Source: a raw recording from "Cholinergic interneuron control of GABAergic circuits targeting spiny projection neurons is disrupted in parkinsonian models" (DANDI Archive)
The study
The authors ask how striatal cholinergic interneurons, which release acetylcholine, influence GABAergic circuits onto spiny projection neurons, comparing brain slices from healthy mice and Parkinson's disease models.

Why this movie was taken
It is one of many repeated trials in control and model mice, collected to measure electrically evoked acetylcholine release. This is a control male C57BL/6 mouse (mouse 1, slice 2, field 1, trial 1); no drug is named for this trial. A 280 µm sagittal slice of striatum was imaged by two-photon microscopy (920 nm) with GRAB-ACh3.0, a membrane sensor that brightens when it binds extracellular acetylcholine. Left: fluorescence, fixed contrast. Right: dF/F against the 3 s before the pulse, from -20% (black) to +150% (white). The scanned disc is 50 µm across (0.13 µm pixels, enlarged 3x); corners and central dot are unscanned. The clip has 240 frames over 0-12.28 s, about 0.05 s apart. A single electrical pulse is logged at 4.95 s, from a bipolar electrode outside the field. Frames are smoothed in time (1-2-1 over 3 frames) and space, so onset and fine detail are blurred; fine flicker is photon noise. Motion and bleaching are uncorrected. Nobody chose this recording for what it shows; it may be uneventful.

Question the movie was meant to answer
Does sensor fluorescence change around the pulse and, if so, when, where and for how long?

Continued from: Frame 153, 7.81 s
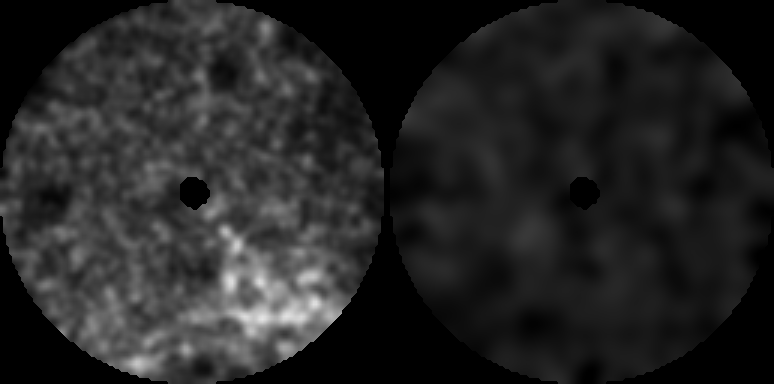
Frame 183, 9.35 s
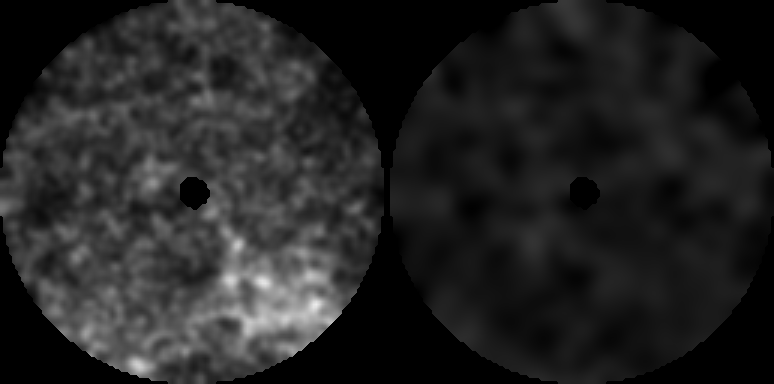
The striatal neuropil stays at rest to about 4.4 s after the pulse, with no second synchronous acetylcholine release. GRAB-ACh3.0 patches rearrange between views a quarter of a second apart. The dips at 8.58 s in the lateral neuropil and at 9.35 s along the sensor-poor upper margin appear in single views, so photon noise explains them better than local falls in acetylcholine.

The overall deficit deepens slowly, from about 3% to nearly 5% below the pre-pulse reference, in bright and dim neuropil alike. Its gradual, even course continues the loss seen before the pulse, so slow bleaching remains likelier than lower ambient acetylcholine.

This quiet shows that the response has ended, not that the cholinergic terminals have recovered. Muscarinic M2/M4 autoreceptors restrain acetylcholine release (PMC6587740), and vesicle supply may also take time to recover; only a second pulse could test either here.

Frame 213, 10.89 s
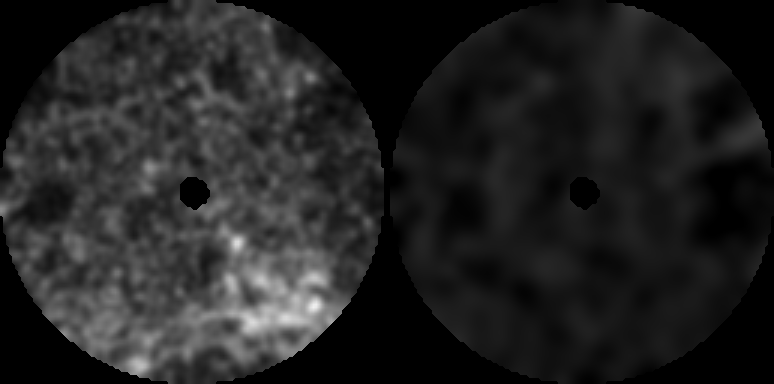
The striatal neuropil stays at rest to about 5.9 s after the pulse, with no second synchronous acetylcholine release. GRAB-ACh3.0 dF/F remains near or slightly below baseline, and the deficit does not clearly deepen, so if bleaching causes it, the loss is slow.

The largest departure is a pair of dips at 10.89 s along the sensor-poor lateral margin, separated by a weakly raised streak. They were not building at 10.64 s, and sensor fluorescence is sparse there, so few photons or slight tissue movement explain them better than acetylcholine. A real fall in ambient transmitter should spread across several micrometres rather than sit beside a rise, and a release in the streak cannot be told from noise in one view.

The bright sector and the rounded gaps keep their places, so lost focus is unlikely to be hiding another large volley. Scattered cholinergic firing, cleared by acetylcholinesterase, remains possible below detection.

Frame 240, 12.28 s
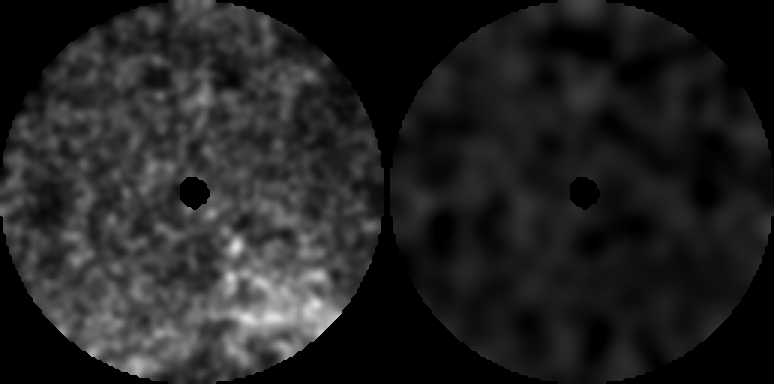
The striatal neuropil ends the recording at rest, about 7.3 s after the pulse, with no second synchronous acetylcholine release. GRAB-ACh3.0 dF/F stays about 5% below its pre-pulse reference without clearly falling further. The paired dips and streak at the lateral margin are gone by 11.10 s, which supports noise over a local change in acetylcholine. Patches look stronger at 12.28 s, both up and down, but the final frame has no later scan to average with, so extra photon noise probably explains them better than renewed release.

Across the trial, one pulse produced one response: it rose within about 0.1 s to some 36 percentage points above the drifting baseline, was strongest in the central and upper neuropil, fell to half in about a quarter of a second, and took about 0.9 s after the pulse to vanish. A single volley from cholinergic axons, ended by acetylcholinesterase together with unbinding from the sensor, probably accounts for it. Scattered firing, an interneuron pause and lasting terminal depression all remain untested here.

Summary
Striatal cholinergic interneurons make up few of the cells, but their dense axons release acetylcholine throughout the neuropil, where acetylcholinesterase clears it quickly. GRAB-ACh3.0 reports acetylcholine bound at sensor-bearing membranes, and in other work its signal outlasts the free transmitter.

From 0 to 4.8 s no coherent release rose above the noise, while the field average sagged steadily from about 9% above to 1-3% below its reference, probably through bleaching. Around the 4.95 s pulse the axons probably fired together: dF/F rose from 4.88-4.93 s and peaked at 5.04 s, about 36 percentage points up over the field, mainly in the central and upper neuropil. It fell at once, without a plateau, to half by about 5.29 s, a quarter by 5.50 s, and into the flicker by about 5.9 s. The decay constant was about 0.3 s; other control fields with the same sensor ranged from 0.2 to 0.5 s, so clearance probably shapes the decay as well as sensor unbinding. No second field-wide response followed up to 12.28 s, and the slow sag continued to about -5%. Scattered cholinergic firing could have continued undetected throughout.

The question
Yes: sensor fluorescence rises around the pulse, and this single trial shows it clearly. The frames at 4.93, 4.98 and 5.04 s show the rise, 5.09 and 5.14 s the early fall, and 5.24-5.81 s the return, so the visible response lasts about 0.9 s, the last part only as a field-wide average. It covers most of the central, upper and lateral field, weakens downward through the bright sector, and is nearly absent at the lower margin.

Exact onset and individual release sites are answered only partly. Smoothing blends frames and lets the response appear before the logged pulse, and the centre-first rise recurs in other control fields, so it probably reflects scan order rather than where release began. One trial without drugs cannot prove the source of the acetylcholine or show how disease changes it.

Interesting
1. The response falls from more than 45 points in the upper neuropil to about 8 or fewer at the lower margin, although resting fluorescence there is ample. None of the four other control fields examined shows such a one-sided loss. The bright sector follows the same gradient, its inner part responding as well as dimmer neighbours, so brightness alone does not explain it. Fewer recruited release sites, or unresponsive fluorescence confined to that margin, could. I am confident of the difference in this trial, but not of its cause. Repeat trials, saturating acetylcholine and cholinergic axon labelling would help.

2. No clear undershoot or rebound follows the response through 12.28 s once the slow sag is allowed for. Interneurons may not pause together, or the sensor may miss low ambient acetylcholine. I am confident only that no large rebound occurred. Simultaneous interneuron recordings, and muscarinic antagonist or tetrodotoxin applied during baseline imaging with a more sensitive non-muscarinic sensor, would test this.

3. Neuropil beside the centre stands out at 5.14 s in both fluorescence and dF/F because it has fallen less than its surroundings since its own peak at 4.98-5.04 s, possibly marking denser release or slower clearance. My confidence is low: the spot is small, was already somewhat bright at rest, and mostly blends into its surroundings as the response fades. Averaging aligned trials would show whether it recurs, and blocking sodium or calcium channels whether it needs release.

